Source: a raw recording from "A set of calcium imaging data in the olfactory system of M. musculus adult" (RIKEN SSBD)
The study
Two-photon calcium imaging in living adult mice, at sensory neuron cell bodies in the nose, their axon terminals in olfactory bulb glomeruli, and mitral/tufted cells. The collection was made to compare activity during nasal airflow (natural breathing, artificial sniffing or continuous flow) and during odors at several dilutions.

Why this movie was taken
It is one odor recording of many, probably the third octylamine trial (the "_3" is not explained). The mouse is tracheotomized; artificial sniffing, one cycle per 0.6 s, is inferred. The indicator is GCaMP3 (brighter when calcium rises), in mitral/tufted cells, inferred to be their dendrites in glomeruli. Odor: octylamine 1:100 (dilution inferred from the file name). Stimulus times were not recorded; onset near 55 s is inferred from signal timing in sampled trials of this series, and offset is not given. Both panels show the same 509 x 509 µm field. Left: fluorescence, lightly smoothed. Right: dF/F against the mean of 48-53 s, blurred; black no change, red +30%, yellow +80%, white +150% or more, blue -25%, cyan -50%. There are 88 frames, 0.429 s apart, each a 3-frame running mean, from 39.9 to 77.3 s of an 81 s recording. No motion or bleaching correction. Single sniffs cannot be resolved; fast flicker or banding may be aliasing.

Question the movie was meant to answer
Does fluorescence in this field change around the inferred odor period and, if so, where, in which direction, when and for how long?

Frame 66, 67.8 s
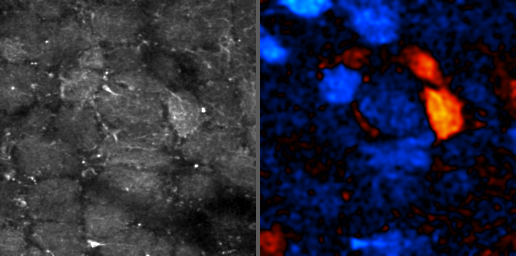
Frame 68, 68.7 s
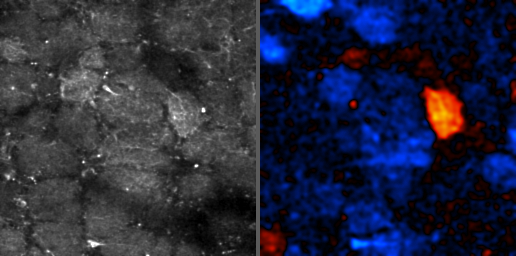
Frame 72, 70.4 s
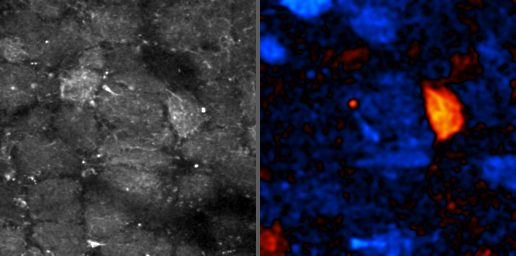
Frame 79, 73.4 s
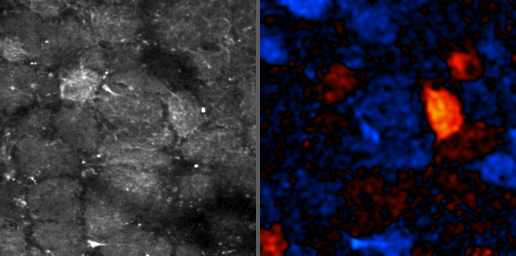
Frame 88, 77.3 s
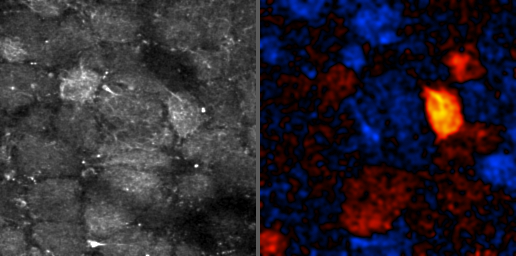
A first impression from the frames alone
A glomerulus with no odor rise becomes excited only after the apparent odor end. Seen: this small area is a non-excited, slightly low hole bordered by lit processes at 55.8-58.0 s. It starts to rise near 70.4 s, gains a clear outline by 71-73 s (mean about +18%, core about +30%) and stays up to the end. Inference: a delayed off-response, from post-inhibitory rebound, disinhibition, or a receptor blocked by octylamine at high concentration and freed as it clears. The slow growth over about 3 s, some 3 s after the common fall, suits gradual clearance better than an immediate rebound. A spontaneous event is possible, but it is larger and longer than those seen before the odor.

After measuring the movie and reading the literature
One glomerulus lights up after the odor stops
In a mouse smelling octylamine, one small unit of the olfactory bulb stays unlit while the odor is apparently on, then brightens by about half over the ten seconds after other units switch off, and it does so in all three recordings of the same field.

What the movies cannot show comes first. Odor duration, dilution, air-only trials and sensory axons were not available for this field, and odor offset is itself inferred from the common fall. The cause is therefore untested.

What is seen is firm. During the presumed octylamine presentation most responding glomeruli light up or dim soon after 55 s, and most excited ones fall together near 67.5-68 s. One small glomerulus, between the round late one and the branched upper one, is unlit or slightly dim during the odor and climbs afterwards, ending over 50% above baseline. It does so in 3 of 3 trials of this one field. I defined its region from the other two trials only. The core step is +0.60 to +0.63, against at most +0.07 for matched pre-odor steps. Late maps correlate above 0.9 between trials.

Could processing produce it? Shifts are at most 0.15 pixel, adjoining tissue does not brighten, and subtracting that tissue leaves the rise at +59 to +63%. The three-frame running mean blurs onsets by about 0.4 s but cannot create a ten-second rise. The movie ends at 77.3 s, so the return is unseen.

The first reader's timing needs correcting. Fits place the start at 67.4-68.1 s, within about 0.7 s of the common fall; against this, the core clears baseline noise only at 69.1-70.9 s. The climb begins with the fall and becomes obvious later, so slowness alone does not favour odor clearance.

On mechanism the measurements pull both ways. Three dimmed comparison regions also end slightly above baseline, as release from inhibition would predict. But five of seven suppressed regions, including the deepest, stay below it, whereas this one rises most. Its close correlation with a recovering neighbour (0.98) is unspecific, because other suppressed regions reach the same value. Once nearby dimming is subtracted, its suppression is only 1-10%. A circuit release remains my first choice at about 0.4, with a receptor-level effect close behind at 0.3, helped by a neighbour that stays lit to the end. An airflow change at valve closure is not excluded.

OFF responses of this kind are published: mitral/tufted glomeruli in awake mice show persistent OFF patterns opposed to ON patterns, including rebound after suppression, and juxtaglomerular neurons show OFF responses. The probable source paper could not be read, and its Figure S4 may plot these traces. What is left as new is one reproducible example with weak prior suppression.

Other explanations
1. Receptor-level effect: octylamine at this dose blocks the receptor, or drives its sensory neurons into depolarisation block, and falling odor then excites it. About 0.3. For: one glomerulus in 3 of 3 trials far exceeds the rest whatever its prior suppression; the neighbour at (182,113) stays +59-69% lit to the end, so lingering odor or drive is plausible. Against: the climb begins at the common fall, which weakens, though does not exclude, slow clearance. Untested: axon imaging and dilutions.
2. Intrinsic post-inhibitory rebound alone. About 0.1. Against: size does not follow suppression depth, and the rise lasts many seconds.
3. Airflow change when the odor valve closes, exciting a mechanosensitive glomerulus. About 0.1. For: offset locking and no valve or flow trace. Against: slow and sustained. Untested: air-only trials.
4. Long-delayed response to odor onset rather than offset. About 0.05. Duration was not varied, so only the coincidence with the common fall argues against it.
5. Motion, focus, blood-volume or display artefact. About 0.05. Shifts at most 0.15 px; nearby tissue does not brighten. The site abuts a dark area, so a local vessel effect cannot be wholly excluded; unsubtracted detector offset affects the percentage, not the direction.
6. Spontaneous event. Below 0.01: 3 of 3 trials.

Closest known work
Nearest: PMC13066794 (passages opened): two-photon imaging of mitral/tufted dendrites in glomeruli of awake Thy1-GCaMP6f mice. Distinct sets of glomeruli respond during and after odor, OFF patterns are anticorrelated with ON patterns and persist, and rebound excitation after suppression is named. Same: tissue, signal and kind of event. Differs: awake mice, no artificial sniffing, a four-odor set (ace, msc, eug, als) without octylamine, population analysis. Left as new: only one identified glomerulus with a large late rise to octylamine, preceded by weak suppression, repeated in 3 of 3 trials.

PMC3578271 (passages opened): mouse juxtaglomerular neurons with transient OFF calcium responses whose latency follows odor duration. Differs: interneuron cell bodies, 2 s pulses, transient.

PMC6397952 (passages opened): some mitral/tufted cells signal concentration decrements. Differs: spikes, fast, awake.

PMC8059884 (passages opened): suppressive mitral/tufted calcium responses nearly always accompany reduced glutamate input, which speaks against a lateral-inhibition account. Offset excitation was not seen in the passages read.

PMC7335155 (passages opened): widespread receptor antagonism in sensory neurons, for mixtures; no offset excitation in the passages read.

PMC11908152 and PMC5517565: opened and searched for offset or off responses, no match.

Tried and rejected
Spontaneous event: rejected by 3 of 3 repetition and a pre-odor null. Drift, duplicated frames, general brightening: rejected. A silent 3 s gap after the common fall: not supported by breakpoint fits, although the 4 sd crossing is 1-3 s late. Rebound size set by suppression depth: rejected across the regions measured. The r = 0.98 match to the region at (77,85) as evidence of shared cause: tested and dropped, since other regions give up to 0.98. Excitation at 55-58 s in the whole ROI: nearly absent in the core, treated as bleed. Search for other off-only sites: only this one and fragments of the suppressed glomerulus near (77,85) passed in all three trials. Circuit, receptor and airflow causes cannot be separated here.

